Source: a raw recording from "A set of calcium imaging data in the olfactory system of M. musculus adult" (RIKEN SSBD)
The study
Two-photon GCaMP imaging in living adult mice of olfactory sensory neurons and of mitral/tufted cell dendrites in the olfactory bulb, under controlled nasal airflow and odor presentation. Series vary airflow rate, odor, odor dilution, and periodic versus continuous airflow.

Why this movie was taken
It is one trial of a valeraldehyde/benzaldehyde concentration series in a tracheotomized mouse. Here the odor is valeraldehyde 1:900 (read from file label 'Var900'), with artificial sniffing at one cycle per 0.6 s (inferred). GCaMP3 reports calcium in mitral/tufted cells (dendrites in glomeruli, inferred). Both panels show the same 509 x 24 µm strip, 0.66 µm per pixel. Top: gray fluorescence. Bottom: dF/F against the mean of 48-53 s; black no change, red +30%, yellow +80%, white +150% or more (clipped), blue -25%, cyan -50%. There are 207 frames, 0.106 s apart, each the mean of 3 scans, covering 48.0-69.8 s of a 73 s recording. Stimulus times were not recorded; onset near 55 s is inferred from other sampled trials, and offset is not given. There is no motion or bleaching correction, so movement or drift can alter dF/F.

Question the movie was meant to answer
Does mitral/tufted calcium change around odor presentation at this dilution, and if so where along the strip, in which direction and with what timing relative to the sniff cycle?

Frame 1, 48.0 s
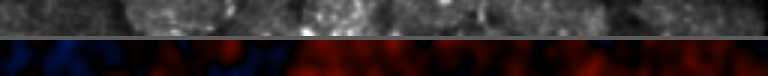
The strip crosses a row of olfactory bulb glomeruli, where mitral and tufted cells spread their apical dendritic tufts to receive input from olfactory sensory neurons. GCaMP3 in these dendrites shows the tufts as rounded, grainy territories tens of micrometres wide, with dimmer gaps between them that probably hold periglomerular cells, vessels or unlabelled neuropil. In the mouse, each glomerulus collects axons from sensory neurons expressing one odorant receptor. Their glutamate depolarises the tufts, calcium enters, and local interneurons and granule cells limit or suppress the output, so an odor can raise calcium in some glomeruli and lower it in others.

Tracheotomy separates breathing from nasal airflow, so the imposed 0.6 s cycle sets when odor reaches the epithelium. The trial asks which glomeruli valeraldehyde at 1:900 recruits or suppresses, and whether calcium follows each sniff.

The circuit is now at its pre-odor baseline, about 7 s before the inferred onset. Several neighbouring tufts sit modestly above their reference mean, while the territories toward one end lie slightly below it. This could be ongoing activity or airflow-driven input, since sensory neurons are known to respond to pressure too, but noise or slight tissue movement could produce the same pattern in a single frame.

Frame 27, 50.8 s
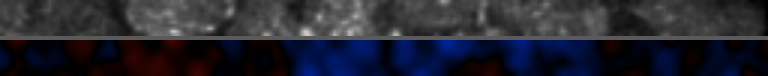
The circuit is still at its pre-odor baseline, but that baseline is rhythmic: each main glomerulus gains and loses calcium about once per 0.6 s airflow cycle. The large round glomerulus peaks at about 48.4, 49.1, 49.6 and 50.2 s and falls in between. The grainy, brighter tuft beside it peaks at about 48.6, 49.2, 49.8 and 50.4 s and is low again now, while the territories beyond it partly follow.

The swings are only about 5-10% either way, change sign and stop near the tuft borders, and the tissue does not shift sideways in step with them. This weakens the earlier suggestion of pixel noise or movement, though small focus shifts remain possible. Shared input to sister mitral/tufted dendrites would give such whole-tuft coherence. Airflow on sensory neurons probably supplies it: in other work, olfactory bulb cells lock to the sniff rhythm without odor, probably in part through mechanosensation by sensory neurons (PMC7378796). The round glomerulus and its grainy neighbour peak at different points of the cycle. Any odor response must exceed this ongoing rhythm.

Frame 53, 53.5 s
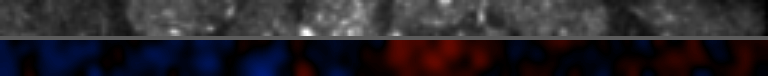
The glomeruli are still at baseline, with their calcium entrained to the imposed airflow and each tuft keeping its own place in the 0.6 s cycle. The round glomerulus peaks first. The broad, more distant tuft follows about 0.1 s later, the grainy tuft just after it, and the tuft beyond the grainy one about 0.1 s later again. Tissue at the opposite end, on the far side of the round glomerulus, peaks between these and the next round-glomerulus peak. The order holds cycle after cycle: the round glomerulus is high at 52.7 s, the grainy and broad tufts at 52.8 s and the opposite end at 53.1 s.

Swings are about 4-8% either way on average and add up to no sustained rise, consistent with odor not yet having arrived. Sensory neurons responding to each air pulse probably drive the tufts, while differences in input latency, in mitral versus tufted cell contributions and in periglomerular inhibition could stagger them. Cycle-locked sideways movement is too small to explain the rhythm, and a single focus shift would not readily give several different phases.

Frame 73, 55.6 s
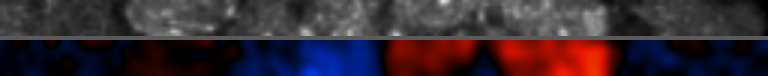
Odor-evoked excitation has probably just begun, and it is selective. The broad, more distant tuft is at the trough of its airflow rhythm at 55.5 s, about 7% below baseline, then at 55.6 s its calcium jumps to 20-30% above it, beyond its largest earlier swing of about 13% at 54.0 s. The rise is strongest in the part farthest from the grainy tuft. The tuft beyond the grainy one passes its usual small peak at 55.3 s, falls, and now climbs as well, to about 12%. The gap between them stays near baseline, and so do the round glomerulus and the far end of the strip, which argues against a focus shift of the whole tissue.

At the matching airflow phase 1.8 s earlier the broad tuft was only about 6% up, so routine sniff drive does not explain the jump. Valeraldehyde probably reached the epithelium, and receptor-matched sensory axons released glamate onto these dendrites, with calcium entering within a single 0.1 s step. The tufts' unequal rises would fit different receptor affinities or latencies.

The grainy tuft falls, but only slightly below its dips at 54.2 and 54.9 s, so suppression is not yet established. Nor is it clear whether the excitation will last.

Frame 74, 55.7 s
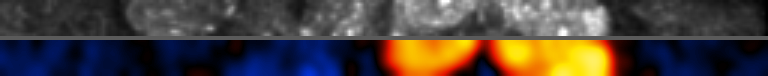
The odor-evoked excitation is now unmistakable, with calcium surging in the same two tufts within one 0.1 s step. The broad tuft climbs from roughly 20-30% above baseline to 65-90%, still highest in the part farthest from the grainy tuft. The tuft beyond the grainy one goes from about 12% to nearly 60%, and both visibly brighten in raw fluorescence. Its near catch-up suggests that part of their earlier inequality was a short lag, not only a difference in receptor affinity.

The steep rise probably reflects a synchronized sensory volley during one inhalation, with depolarization and spiking opening calcium channels across the sister dendrites; GCaMP3's own kinetics may slow what we see. The narrow gap between the tufts stays well below its neighbours, so activation respects glomerular borders.

The two sides of the grainy tuft now part. The side next to the surging tuft returns toward baseline, while the outer side stays about 12% low, although its airflow rhythm should by now be carrying it above baseline. The round glomerulus also misses its usual peak and slips just below baseline. Withheld sensory drive or fast inhibition could explain either, but one missed upstroke is thin evidence.

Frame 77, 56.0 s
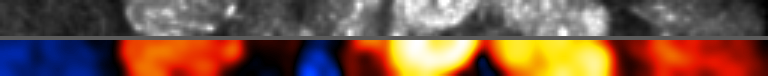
Valeraldehyde is now driving a second, later group of glomeruli, so the response spreads in sequence. The round glomerulus and the tuft at the far end beyond the broad one are still near baseline at 55.8 s, then rise together to about 12% at 55.9 s and 30-40% now. They lag the first pair by about 0.3 s, half a sniff cycle. Slower or weaker receptor activation could delay their sensory input. The round glomerulus starts to climb just where its airflow rhythm normally turns up from its trough, so odor may be amplifying an existing rhythm there.

The broad tuft reaches about 100% at 55.8 s and slips to 85%, while the tuft beyond the grainy one overtakes it, at 115% overall and 130-145% in its brightest part. Their early inequality therefore mostly reflected timing, and says little about affinity.

The grainy tuft is divided: its side next to the active tuft rises by about 20-30%, perhaps partly through scattered light, while its other side stays about 10-15% below baseline and has now missed a whole airflow peak. The opposite end of the strip also dips, by about 10%. Reduced sensory drive or interneuron-mediated inhibition becomes plausible, but these dips need to persist.

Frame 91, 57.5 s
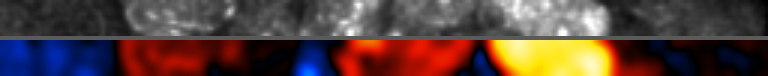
The odor response is splitting into transient and sustained glomerular outputs, with persistent suppression beside them. The broad tuft pulses with the sniff cycle: it peaks at about 120% at 56.3 s, 105% at 56.9 s and 100% at 57.4 s, with troughs near 60% at 56.6 and 57.2 s. Each inhalation therefore seems to bring a fresh sensory volley. The tuft beside it instead runs down almost continuously, from about 120% overall at 56.2 s to 80% by 56.8 s and 25% now. The far-end tuft is back at baseline by 57.0 s. The round glomerulus fires in pulses of its own, about 45%, 55% and 30% at 56.2, 56.7 and 57.3 s, and the tissue between it and the grainy tuft joins weakly at 56.5 and 57.1 s. With one tuft still strongly driven, odor offset is an unlikely explanation for the fading; receptor adaptation, presynaptic inhibition or local feedback could curtail the others.

The outer side of the grainy tuft stays about 10-20% low and the opposite end about 10% low across more than two sniff cycles, and their airflow swings shrink to about a third of the earlier size. That fits loss of ongoing drive or inhibition. In other work, suppression of mitral/tufted calcium was nearly always matched by less glutamate input, giving little support to lateral inhibition (PMC8059884).

The grainy tuft's inner side keeps pulsing as its neighbour dims, so scattered light alone does not explain its earlier signal.

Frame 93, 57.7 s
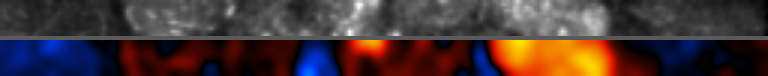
The broad tuft enters its third trough since the response began, so its shared sensory drive has probably paused between inhalations. Its calcium falls from about 100% to 57% above baseline, 0.5-0.6 s after the last trough at 57.2 s and just over a second after the one at 56.6 s, which fits the 0.6 s cycle better than adaptation or odor offset. A loss of more than a third in 0.2 s suggests that calcium entry has largely stopped, with GCaMP3 decay setting the visible pace.

The other excited glomeruli fall at the same moment for reasons of their own. The neighbouring tuft continues its steady decline, from about 25% to under 10%, and the round glomerulus drops from 15% to 5% between its own pulses.

The outer grainy tuft stays about 15-20% low and the opposite end about 10% low without deepening, so their suppression does not track this fall. One patch on the grainy tuft's inner side holds near 40% while the neighbouring tuft nears baseline, pointing to locally sustained dendritic activity.

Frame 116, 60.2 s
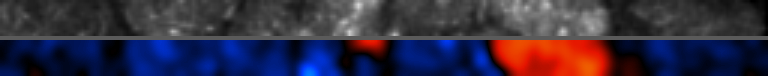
The broad tuft is still driven by odor and follows every sniff, but each pulse is a little smaller than the last. Its calcium peaks at about 95% at 58.1 s, 90% at 58.7 s, 80% at 59.2 s and just under 80% at 59.9 s, with troughs of about 45, 40, 35 and 35% at 58.4, 59.0, 59.6 and 60.2 s. Regular spacing of 0.6 s fits fresh sensory input with each inhalation. The steady decline since the first peak, about 120% at 56.3 s, points to slow adaptation of that input, presynaptic inhibition or gradually falling odor delivery.

The other excited glomeruli do not rebound with it. The round glomerulus and the tuft beside the broad one sink to about 10% below baseline, perhaps through adaptation or inhibition, although bleaching or drift could lower them slightly. The grainy tuft's inner patch weakens but still pulses with the sniff.

The outer grainy tuft stays about 15-20% low. The opposite end remains suppressed too, averaging about 9% low, but its airflow swings are growing back, so it touches 5% below baseline at each recent peak. Unequal recovery makes one uniform drift unlikely.

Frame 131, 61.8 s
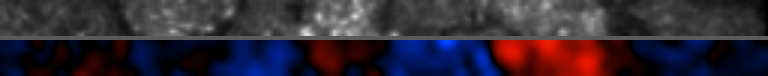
The broad tuft's odor response is failing while a suppressed tuft recovers, so the network is probably starting to return toward its airflow-driven baseline. The broad tuft still gives pulses of about 70% at 60.5 s and 65% at 61.1 s, with troughs near 25%, but the next one reaches only about 35% at 61.5 s and calcium is down to 20% now. Slow adaptation can explain the earlier decline, but a pulse barely half the size of its predecessor suggests that odor drive itself is stopping.

The large pulses also come about 0.06 s earlier in the cycle than this tuft's pre-odor rhythm. In other work, strongly excited mitral cells advance their firing within the sniff in this way (PMC7378796), although the changed shape of the calcium wave could contribute.

The grainy tuft's inner patch dips at 60.9 and 61.5 s, one cycle apart, as the round glomerulus comes closest to baseline, showing their different phases.

Between 61.5 and 61.8 s the outer grainy tuft jumps from about 15% below baseline to 5% above, and its raw fluorescence brightens. That speed fits returning sensory drive or release from inhibition rather than slow drift or bleaching. The opposite end also reaches baseline, but the tuft beside the broad one stays low. Odor offset is plausible, not proven.

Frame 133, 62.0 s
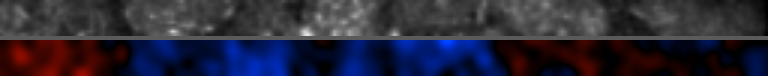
The broad tuft has nearly lost its odor-evoked calcium, reaching its lowest level since the response began. It drops from about 20% to 11% and then 4% above baseline, and its raw fluorescence dims. The 62.0 s low fits the earlier 0.6 s trough series, but those from 59.0 to 61.4 s stopped at about 25-40%. Residual excitation is therefore fading as well as pausing between sniffs. Odor clearance would explain this, as would adaptation, and the next peak should help show which.

The opposite end, suppressed during the response, rises to about 9% above baseline. Its pre-odor peaks at 51.2 and 53.1 s fall at nearly the same phase if the cycle stayed regular, so airflow-driven activity is probably returning there, perhaps with some rebound from inhibition.

The grainy tuft dips again, its outer side to about baseline and its inner side 10% below. The 61.8 s jump was therefore partly a sniff-phase swing, but the outer side's trough is now much shallower than its 15-20% lows up to 61.5 s, so its suppression is lifting too. The round glomerulus and the tuft beside the broad one stay low.

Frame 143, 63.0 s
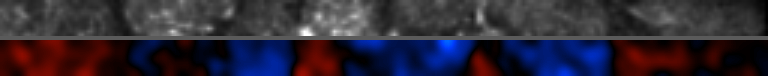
The broad tuft's odor response has ended: the next expected peak never comes. Its calcium slips below baseline by 62.2 s and sinks to about 10% low by 63.0 s, longer than one sniff cycle, so 62.0 s was not just another trough. Odor offset is now the simplest reading, because suppressed territories recover over the same half second in which the broad tuft collapses. The undershoot, shared with the tuft beside it and the tissue between the round and grainy tufts, could reflect sensory adaptation, lingering inhibition or a calcium-dependent afterhyperpolarization; the broad tuft's own airflow rhythm has almost vanished with it.

Airflow-driven rhythm has meanwhile returned to the round glomerulus. It peaks about 12-14% above baseline at 62.2-62.3 s and 62.8 s, falling to baseline at 62.5 and 63.0 s. The outer grainy tuft follows about 0.1-0.2 s later, peaking at 15-20% at 62.4 and 62.9 s, so its suppression has lifted, while its inner side stays mostly near or below baseline. The opposite end rises to 8-15% above baseline and overshoots its pre-odor level. Staggered phases fit different input latencies better than whole-tissue movement.

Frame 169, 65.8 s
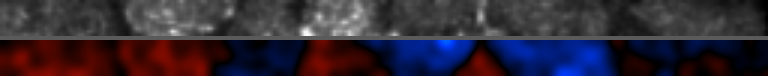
The network has settled into airflow-driven rhythm without restoring the glomeruli valeraldehyde drove hardest. The broad tuft stays about 10-13% below baseline and the tuft beside it about 5-11%, now for over 3 s, and their sniff modulation is below a fifth of its pre-odor size. Sensory adaptation, presynaptic inhibition or a lasting afterhyperpolarization could hold them down. Loss of the airflow rhythm itself points to weak sensory drive or blocked transmission rather than only a dimmer signal. Uniform bleaching fits poorly, because other glomeruli sit above baseline.

The previously suppressed outer grainy tuft instead strengthens. Its peaks grow from about 15% at 63.0 and 63.5 s to 20% at 63.7 s and just under 30% at 64.2 s, then hold there at 64.8 and 65.4 s, falling to about 3% between them. It is on its way up again, near 10%, at 65.8 s. Its sniff response has grown, and its mean level with it, probably through rebound or waning inhibition. Its inner side swings more widely too.

The round glomerulus keeps peaking once per cycle at about 10%, for instance at 64.0, 65.1 and 65.8 s, out of step with the grainy tuft. The tissue between the two recovers toward baseline, so its undershoot, after a much weaker excitation, was briefer.

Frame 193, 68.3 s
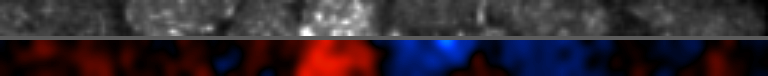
The bulb stays in its post-odor state: airflow-driven rhythm where valeraldehyde excitation was weak, and depressed calcium where it was strongest. The grainy tuft swings widely every cycle, its outer side reaching about 30% above baseline at 66.5 s and 22-26% at 67.2, 67.8 and 68.3 s, no higher than before, so its recovery has plateaued. At 67.5 s its outer side returns to baseline and its inner side falls about 10% below. Stronger sniff modulation and a higher mean level both contribute, because the outer side's troughs now stop near baseline.

The round glomerulus keeps its own phase: high at 65.8 and 67.0 s, low at 66.2 and 67.9 s. The tissue between it and the grainy tuft rises weakly at 66.2 and 67.5 s, when the grainy tuft is low. The opposite end stays about 5-17% above baseline.

The broad tuft is beginning to recover: it lifts from 14% low at 66.3 s to 7-8% low at 68.2-68.4 s, and small sniff pulses reappear in it at 67.7 and 68.3 s. Its neighbour, 12% low, shows no such return. When benzaldehyde was given to this same strip and did not excite the broad tuft, that tuft kept its rhythm and stayed at or above baseline afterwards, while the glomeruli benzaldehyde excited were the ones left low. The depression therefore follows odor excitation rather than position, so adaptation, presynaptic inhibition or afterhyperpolarization fits better than local focus drift.

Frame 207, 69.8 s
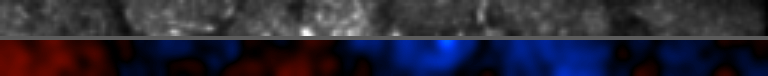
The bulb ends the recording in its airflow-driven state, with the odor-depressed pair still low more than 7 s after their excitation ended. The grainy tuft follows each cycle: its outer side peaks about 25% above baseline at 68.3, 69.0 and 69.6 s, and returns almost to baseline at 68.6, 69.3 and 69.8 s. The opposite end runs nearly in antiphase, highest when the grainy tuft is low, and its mean has sunk back toward baseline. Different input latencies probably stagger them, since the tissue shows no sideways shift in step with the cycle.

The broad tuft's recovery continues but stays partial. It reaches about 5% low at 69.0 and 69.5 s and falls to 10-12% low at 68.6, 69.3 and 69.8 s, against a nearly flat 13-14% low around 66 s. These small swings follow nearly the same phase as before odor, so sniff input is reaching it again at roughly a third of its former strength. Its neighbour stays 12-14% low with almost no modulation. A recovery that differs between adjacent tufts fits glomerulus-specific adaptation or presynaptic inhibition. The round glomerulus keeps a full airflow rhythm of about 5-9% either side of baseline.

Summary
Mitral/tufted dendrites gather receptor-specific sensory input in glomeruli, where local circuits shape it. Before odor, most tufts carried small calcium swings (about 4-8%) once per 0.6 s airflow cycle, each at its own phase. From 55.6 s, valeraldehyde probably excited the broad tuft and the tuft beside it, reaching about 75% and 57% above baseline at 55.7 s. The round glomerulus and far-end tuft followed 0.3 s later, more weakly.

Responses then diverged. The neighbouring tuft peaked near 120% (about 150% in its brightest part) at 56.2 s and fell to 25% by 57.5 s. The broad tuft pulsed with every sniff, its peaks declining from about 120% at 56.3 s to 65% at 61.1 s, then collapsed to baseline by 62.1 s. The outer grainy tuft was about 15% low and the opposite end about 10% low during excitation, both with reduced rhythm; both recovered at 61.7-62.1 s, as the broad tuft collapsed, and then overshot. Afterwards the excited pair stayed about 10% low and nearly lost its airflow rhythm. By 69.8 s the broad tuft had begun to recover and its neighbour had not.

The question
Largely answered for this trial. Calcium rises in selected glomeruli and falls in others: 55.6-56.3 s shows the onset and second wave, and 57.7 s the sustained broad-tuft response. The broad tuft's ten or so pulses follow the 0.6 s cycle and come about 0.06 s earlier in it than before odor, while the opposite end keeps its phase. In a benzaldehyde trial of the same strip, which did not excite the broad tuft, its phase hardly changed. Excited mitral cells are known to advance in this way (PMC7378796), though a changed calcium waveform could contribute. Without a sniff record, phase relative to inhalation is unknown.

Decreases are smaller but probably real. Small bright structures in the outer grainy tuft and in the gap between the excited pair dim from 55.7 s and return by 63.0 s, while others in the round glomerulus and at the neighbouring tuft's edge stay distinct, and sideways drift is under 1 µm. A small focus shift cannot be fully excluded. Without stimulus times or a blank trial, odor latency, offset and dilution dependence remain unresolved.

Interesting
1. The excited pair stays low for over 7 s with muted rhythm. Local drift is unlikely: with benzaldehyde, the glomeruli excited by that odor were left low and the broad tuft was not. After 30 s of odor, habituation of mitral/tufted glomerular signals was traced to sensory neurons rather than their terminals (PMC4585128), so peripheral adaptation is a good candidate here, with moderate confidence. Axon-terminal imaging and GABA-B block would separate it from presynaptic inhibition.

2. Adjacent, nearly synchronous tufts differ in persistence: one fades within about 1.5 s while the other pulses for about 6 s. The fading tuft also faded within about 2 s with benzaldehyde, beside another tuft that pulsed for 6 s, so fading may belong to the glomerulus. Receptor-specific adaptation predicts the same split in sensory terminals; local feedback predicts it only in mitral/tufted dendrites. Imaging both across dilutions would test this.

3. The grainy tuft is divided: its inner side rises while its outer side falls, and its outer airflow swings grow after odor. The split recurs early in the benzaldehyde response, although the two sides share nearly one phase before odor. It may contain two glomeruli, or dendrites with different drive or inhibition. Confidence is moderate. Sparse labelling or receptor-tagged axons would map its borders, and repeated blank trials would test the enlarged rhythm.

